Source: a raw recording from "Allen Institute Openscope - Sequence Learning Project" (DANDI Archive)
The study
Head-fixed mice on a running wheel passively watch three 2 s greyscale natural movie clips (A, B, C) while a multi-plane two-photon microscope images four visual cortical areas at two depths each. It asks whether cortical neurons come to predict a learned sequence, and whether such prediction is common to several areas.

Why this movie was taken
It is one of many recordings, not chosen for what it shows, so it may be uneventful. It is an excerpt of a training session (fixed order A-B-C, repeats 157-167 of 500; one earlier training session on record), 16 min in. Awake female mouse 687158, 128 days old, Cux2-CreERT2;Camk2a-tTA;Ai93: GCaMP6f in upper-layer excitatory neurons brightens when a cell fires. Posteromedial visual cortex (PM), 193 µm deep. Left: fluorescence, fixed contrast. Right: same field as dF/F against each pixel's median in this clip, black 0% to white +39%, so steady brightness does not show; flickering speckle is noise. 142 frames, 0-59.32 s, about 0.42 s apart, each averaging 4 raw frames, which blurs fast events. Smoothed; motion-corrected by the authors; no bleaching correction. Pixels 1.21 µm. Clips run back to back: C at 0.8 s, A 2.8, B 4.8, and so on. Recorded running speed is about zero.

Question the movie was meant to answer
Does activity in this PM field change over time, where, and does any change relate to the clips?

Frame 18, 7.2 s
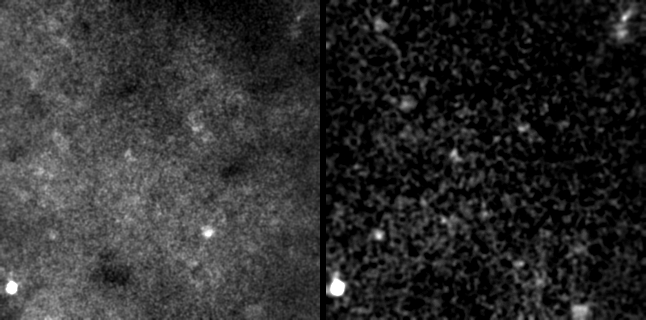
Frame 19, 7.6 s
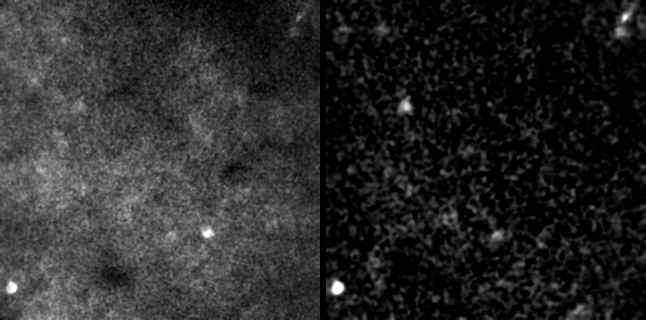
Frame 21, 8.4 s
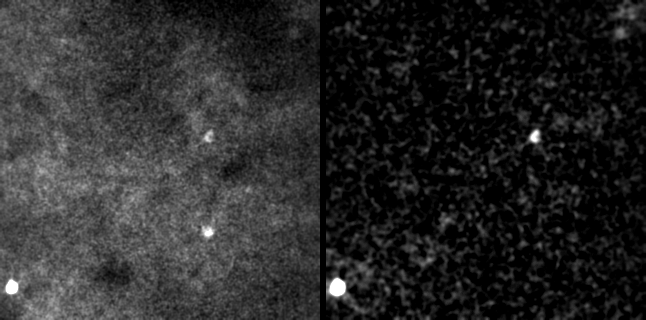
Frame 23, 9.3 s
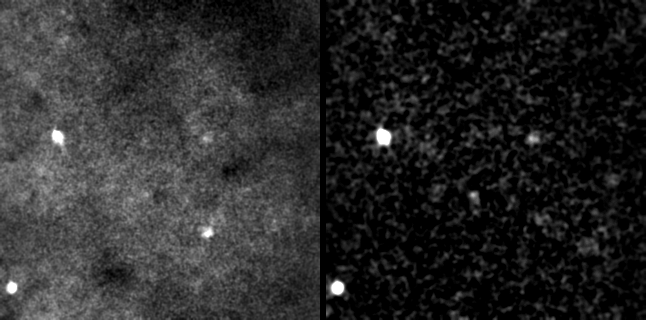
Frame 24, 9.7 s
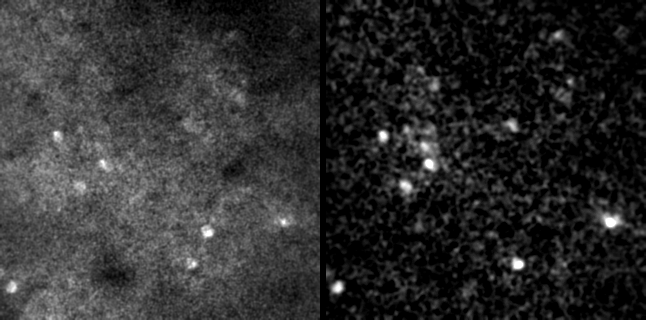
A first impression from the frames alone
The same scattered sources light together at two B-to-C switches, 30 s (five cycles) apart. Seen: at 6.7-7.2 s and again at 37.0 s, weak dF/F spots rise at the same three positions while most of the field is quiet, both times within about 0.4 s of the B-to-C switch. The notes add the late-B neighbour at 6.7 s and weakly at 36.6 s. Known: small groups of cortical neurons can reactivate together, driven by a stimulus or spontaneously. Inference: a sparse ensemble tied to the B-to-C transition is recruited unreliably, perhaps only in some internal states. It differs from the 9.7 s group, which never returned. The signals are weak and the match was found afterwards.

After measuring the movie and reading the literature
Four scattered neurons co-fire near one film moment
In a resting mouse watching a looped film, four widely spaced neurons fired together where clip B gives way to clip C on 3 of 19 passages in two sessions three days apart, which suggests that they share a preferred film moment and good and bad trials, though three events are few and the cause is untested.

The first reader saw faint spots light together at two switches from clip B to clip C, 30 s apart. They are real. Four compact sources, 70 to 260 um apart in posteromedial visual cortex, brighten by 16-65% at 6.7-7.2 s and by 17-22% at 36.6-37.0 s on the same footprints, with shifts of 0.1 px or less. Three share a frame the second time; the fourth comes one frame earlier. Three of the four also fire singly near the same moment. Time-locking is common in this field: a source is about 2.5 times likelier to fire again whole cycles later than at other delays.

Do they fire together more than separate unreliable cells would? Two other recordings show the same patch of cortex. With positions fixed from the first movie, the fixed-order session three days later has one frame with even two of the four active, and in it all four are, at 1 of 9 B-to-C switches. Shuffling trials while keeping each cell's preferred moment rarely gives this (p 0.0008-0.002; about 0.01 with any source left out). Unrelated fields give nothing. In total the group fires at 3 of 19 switches. Everything rests on these three: without them no excess remains (p 0.16-0.17), and the first movie without its defining trial weakens to p 0.09-0.13 when S1, S2 or S3 is dropped. None of six frames with other large groups recurs in full, so I claim this for four cells only.

The link to a learned B-to-C transition is not shown. One cell sometimes starts 0.4 s before C. In random order it fires at three of eight B endings, once before A, and at none of five C onsets without a preceding B; a second cell joins once. Late-B content would explain these two. Of the others, one was out of view and one silent, so the transition reading is untested for them.

What makes a passage good is untested: background activity does not significantly predict it, recorded running was zero, and there are no eye data. Averaging over 0.42 s can hide firing order but cannot create four fixed spots. The first reader's contrast with the 9.7 s group fails, because several of its cells return one and two cycles later.

Sparse, time-locked, gain-variable movie episodes are published for V1 (PMC8397750), as are lasting ensembles (PMC8376248) and shared gain (PMC4534383). What is left is a small PM example, worth checking on all 500 repeats.

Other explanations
1. Noise or chance match found afterwards. For: weak signals, post hoc. Against: z 5-7 on the same footprints, repeated in a second session with fixed ROIs. Under 3%.
2. Motion, focus or brightness artefact. For: image correlation slightly low at frames 17-18. Against: shifts of 0.2 px or less, 0.5% of random points pass 4 sd at frame 84, nothing in unrelated fields. Depth shifts are not measured directly. Under 4%.
3. Independent unreliable cells with the same preferred moment. For: they also fire singly; the excess is three events and vanishes without them. Against: phase-preserving shuffles, p 0.0008-0.002 in the second session, about 0.01 with a source dropped. About 20%.
4. Gaze, blink or pupil deciding whether the feature reaches a shared receptive field. Not testable; a possible mechanism within the best explanation.
5. A learned B-to-C transition ensemble. For: S2 and S3 seen only around the switch; the one joint S1+S4 event in random order preceded C; S4 at B ends followed by C 2 of 2, otherwise 1 of 6. Against: S4 firing before C and at a B end followed by A. Too few to decide. About 10%.
6. Processes of one neuron. Against: separations of about 70 to 260 um, different single firing. Under 3%.

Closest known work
Nearest opened: PMC8397750 (passages). Mouse V1 layer 2/3 excitatory cells under repeated natural movies show sparse episodes precise in movie time and variable in gain; tensor components group co-active cells with shared gain. Same: sparse time-locked episodes, variable gain, the same timing on later days. Left as new here: area PM, a looped three-clip sequence, and one four-cell group recruited together at 3 of 19 passages.
PMC8376248 (passages): layer 2/3 visual ensembles, many preserved for days to weeks. Same: same cells co-fire days apart. Differs: far larger samples; not one clip boundary.
PMC4534383 (passages): shared gain and offset explain co-variability, stronger for similarly tuned cells. Differs: gratings and plaids, whole-population factors.
PMC10849505 (passages): sequence training makes V1 layer 2/3 responses sparser and biased to onset or just before the next transition. Differs: 250 ms gratings, trial averages.
PMC10619982 (abstract only): movie-fields in mouse visual areas and hippocampus.

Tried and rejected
Display scaling: re-measured from the left panel with gamma undone. Bleed from the lower-left neuron into S2: its peak is at (11,274) in frames 17 and 89, when that neuron is dark. Reader's claim that the 9.7 s group never returned: rejected. Events read from a 5 px maximum in rec_16015246 (S1 at 28.2 and 32.4 s, S4 at 40.0-40.4 s) do not pass 4 sd with the 4 px mean ROI, so I do not use them. Averaging: each frame pools 4 raw frames (0.42 s) and a time may be its start or centre, so sequential firing can look simultaneous and the order around C onset is uncertain by up to one frame; it cannot create spots at four fixed places. Excerpting: about 10 of 500 repeats per session, so the rate of 3 in 19 may not be typical. The authors' motion correction was not re-run from raw. Cell identity over days rests on registration and on footprints agreeing within about 2.5 px, with planes at nominal depths of 193, 170 and 175 um.

